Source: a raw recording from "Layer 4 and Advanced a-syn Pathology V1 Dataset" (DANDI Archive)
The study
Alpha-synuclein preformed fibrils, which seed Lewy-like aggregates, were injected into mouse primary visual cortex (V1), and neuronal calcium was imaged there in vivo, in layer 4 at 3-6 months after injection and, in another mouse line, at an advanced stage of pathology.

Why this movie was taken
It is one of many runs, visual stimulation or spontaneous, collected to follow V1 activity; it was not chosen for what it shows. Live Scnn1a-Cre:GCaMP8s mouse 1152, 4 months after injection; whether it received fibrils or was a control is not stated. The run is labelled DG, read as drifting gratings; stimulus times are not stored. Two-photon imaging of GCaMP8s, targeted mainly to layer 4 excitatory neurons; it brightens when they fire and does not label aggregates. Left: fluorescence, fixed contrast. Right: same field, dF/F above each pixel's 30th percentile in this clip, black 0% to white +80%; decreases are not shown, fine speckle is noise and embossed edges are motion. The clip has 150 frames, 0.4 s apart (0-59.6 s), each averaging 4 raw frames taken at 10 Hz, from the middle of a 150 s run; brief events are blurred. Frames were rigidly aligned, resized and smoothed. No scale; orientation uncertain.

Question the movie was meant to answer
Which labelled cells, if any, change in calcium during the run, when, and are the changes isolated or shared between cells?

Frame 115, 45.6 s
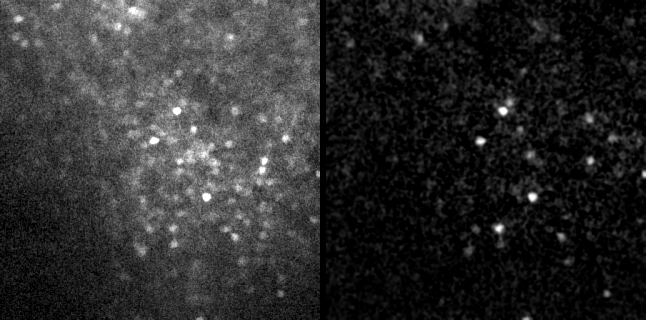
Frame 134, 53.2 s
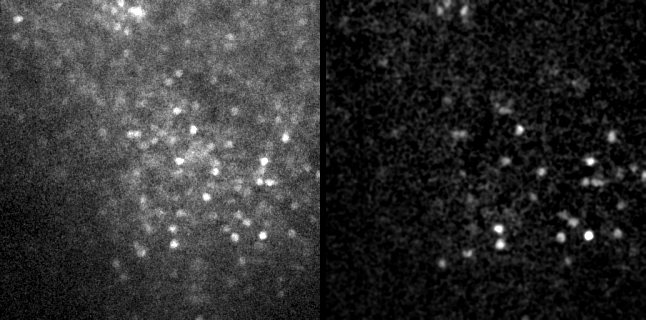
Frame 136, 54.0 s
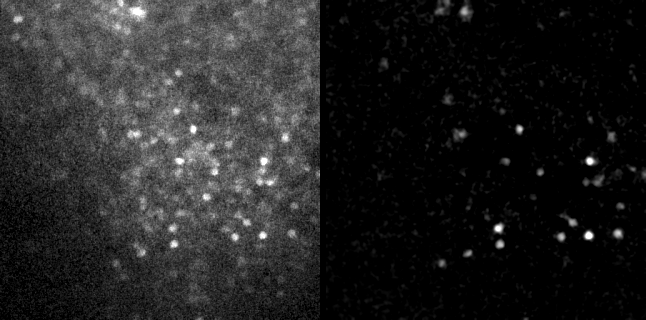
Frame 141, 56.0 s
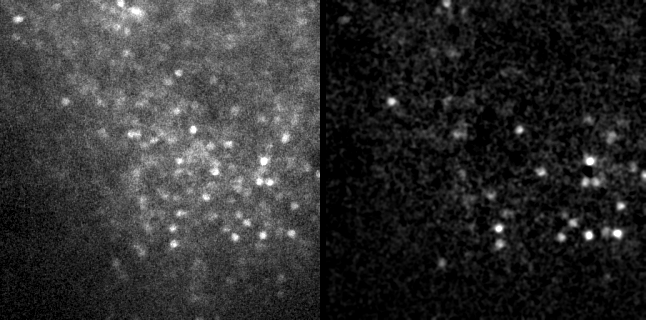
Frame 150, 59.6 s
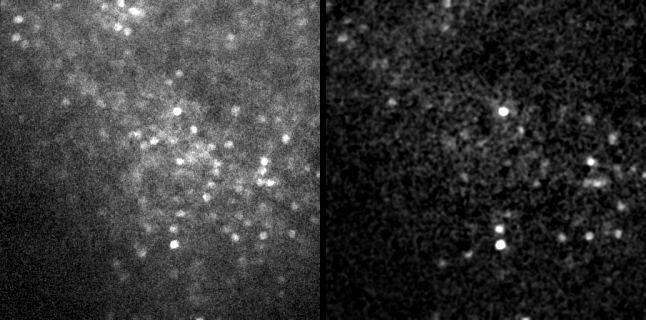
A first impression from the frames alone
The very bright soma drops to or below baseline as its touching neighbour becomes saturated. Seen: the very bright soma is modestly raised at 11.6, 22.4, 38.8 and 42.4 s. Its neighbour brightens at 44.0 s. From about 45.6 s, and most clearly at 52.4-59.6 s, a compact dark spot lies at the bright soma's position, between the saturated neighbour and the side-by-side pair. The surrounding background is above baseline, so this soma is at or below its own 30th percentile. The fluorescence panel also seems to lose the single bright soma there, showing cells on either side. Inference: either this cell stopped a high tonic firing or calcium level while its neighbour fired, or the plane shifted axially at the 43.2 s movement, hiding one soma and revealing another. The first would be a local reciprocal switch in firing; the second would weaken the claim that all late persistent signals are firing. The notes mention that the neighbour rose alone but not this loss.

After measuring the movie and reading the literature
A bright V1 neuron dims beside an active neighbour
In one recording of mouse visual cortex, one neuron that had been bright for about 45 seconds dimmed in steps over 5 seconds and stayed dim for about 10 seconds while the cell touching it stayed bright, but nothing shows that one cell caused the change in the other.

What cannot be tested comes first: there is no depth stack, stimulus timing, treatment label or full-length trace, so neither depth nor cause can be settled. The claim concerns 1 cell in 1 event.

The dimming is real. The bright soma (B) holds 166-186 raw units for 110 frames, partly clipped by the display, then falls to about 134 and stays below its own 30th percentile in 32 of the 33 frames 117-149. Its surroundings do not fall, and its neighbour's halo can only mask the loss. Frame averaging, alignment and smoothing could not make a 10 s loss of one soma; clipping makes the 25% drop a lower limit.

The neighbour (N) turns on at 43.2 s, and for about two seconds both cells are bright side by side. B then declines in steps. In the last two frames B climbs from 117 to 166 while N stays saturated.

Axial drift is the serious rival, about 17%. A background-texture index slides from early to late between 40 and 51 s, roughly with B, and 5 of 20 dimmed cells, B included, recover more than half at the last frame. But the index stays late while B recovers, is only half-early at the start when B is bright, and the spontaneous run of the same field has early-like texture with B dim and N intermittently bright.

A reciprocal switch is weaker, about 5%. In its favour, B is the cell most anticorrelated with N, at -0.84, beyond all 127 circular shifts. Yet two independent steps close in time would do the same, the pair was selected, 12 other cells are as anticorrelated with B, and in the spontaneous run N switches without B (0 of 1 repeats). Among touching neighbours of dimmed cells, 4 of 18 brightened, against 20 of 174 for all cells (p = 0.13); at 14-40 px the rate is the same (50 of 221). The excess is local at most, not specific to contact, and the counts are small. Pooled over six movies, simultaneous opposite neighbours are 2 of 38 near and 315 of 10,069 far (p = 0.34).

The best reading, about 75%, is turnover of sustained activity: B left a high-calcium state as others entered one, in a clip where 13 of 174 cells fall by over 20% and 31 rise by over 25% at some point. That calcium means firing is inferred. Gratings, arousal and pathology remain untested as causes.

No source paper was found. The nearest opened paper, PMC10774145, shows signed recurrent influence in V1, with activation of near cells. What remains new is one instance, not a principle. Its use is as a reminder that the rise-only display hides decreases.

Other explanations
1. Slow axial drift, about 17%. For: the texture index slides with the event; early-late texture correlation is 0.94, against 0.96-0.975 within the early period; many cells rise or fall together; 5 of 20 fallers, B included, recover more than half at frame 150, and the fallers' median return at 149-150 (0.25) is just above the range in other windows (maximum 0.24), so part of the return is shared. PMC7318612 shows axial motion moving two boutons oppositely. Against: B returns while the index stays late; B is bright at index 0.5 and dim in a run with early-like texture; risers do not revert (median -0.01; 3 of 24 do). The index may itself reflect out-of-focus activity.

2. Reciprocal local switch between B and N, about 5%. For: r = -0.84, lowest 0.3% of pairs, and B is the cell most anticorrelated with N; 0 of 127 shifts as negative; fallers lie nearer a riser than other cells (28 versus 47 px). Against: pair chosen for the contrast; one event; 2-6 s lag; before the event partial r is only -0.24; 12 cells besides N are at least as anticorrelated with B; no relation in other4 (partial r 0.0). Lag-tolerant test: 4 of 18 neighbours of fallers are risers, against 20 of 174 for all cells, permutation p = 0.13; 50 of 221 at 14-40 px gives the same 23%, so any excess is not specific to touching cells. Pooled six-movie simultaneous test: 2 of 38 near, 315 of 10,069 far, p = 0.34. These counts are too small to exclude it.

3. Bleaching or damage, about 2%: stepwise fall and partial return argue against.

4. Sideways shift, edge of N, or display baseline, about 1%: shifts at most 0.3 px, and the fall is in the signed left panel.

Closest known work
Nearest: PMC10774145 (opened, passages). In mouse V1, stimulating ensembles activates cells closer than 30 um and suppresses further ones. Same: signed influence between V1 neurons. Differs: causal perturbation, and its near effect is activation, opposite to a suppression reading (no scale here).
PMC7318612 (opened, passages): axial motion makes two boutons change oppositely. Differs: boutons, reference volume.
PMC8643497 (opened, passages): striatal fibrils, layer 2/3 somatosensory calcium imaging, raised spontaneous activity and synchrony. Differs: area, layer, time; no cell-pair switch in the passages read.
PMC6971207 (opened, passages): layer 4 V1 somatic responses to a familiar stimulus decline within session and over days. Differs: averaged evoked responses.
PMC5030095 (opened, passages): locomotion modulation in V1 layers 2/3 and 4. Differs: no paired switch in passages read.
PMC7604497 (not opened; abstract): model of feature-specific suppression between V1 excitatory neurons.
Left as new: only this single instance of one layer 4 soma leaving a bright state of at least 45 s beside a neighbour entering one; no new principle.

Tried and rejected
- Lateral motion: global and local registration, at most about 0.3 px.
- Texture-based plane index: slides with the event but dissociates from B at the start, at frames 149-150 and in other4; within the early and late periods it does not track B positively (r = -0.27 and -0.11). It cannot separate depth from out-of-focus activity.
- The spontaneous run's own texture halves correlate only 0.90, so that scale is loose.
- Neighbour anticorrelation in six movies: medians at 9-13 px range from -0.17 to +0.11.
- The strict simultaneous pair test matched B with one of the pair, not N; the lag-tolerant test found both.
- Fall times: several half-crossings sit at 38 s, the start of the search window, so they are not real onsets.
- The whole-field rhythm of about 4 s cannot be aligned to stimuli.
- other6 (rec_16238921) is the same mouse but a different field or plane.
- Processing: rigid alignment, 4-frame averaging and smoothing cannot create a 10 s loss of one soma; averaging could blur step times by up to 0.4 s. Clipping hides B's true early level. The 60 s excerpt cuts B's recovery and makes its 30th percentile clip-dependent.

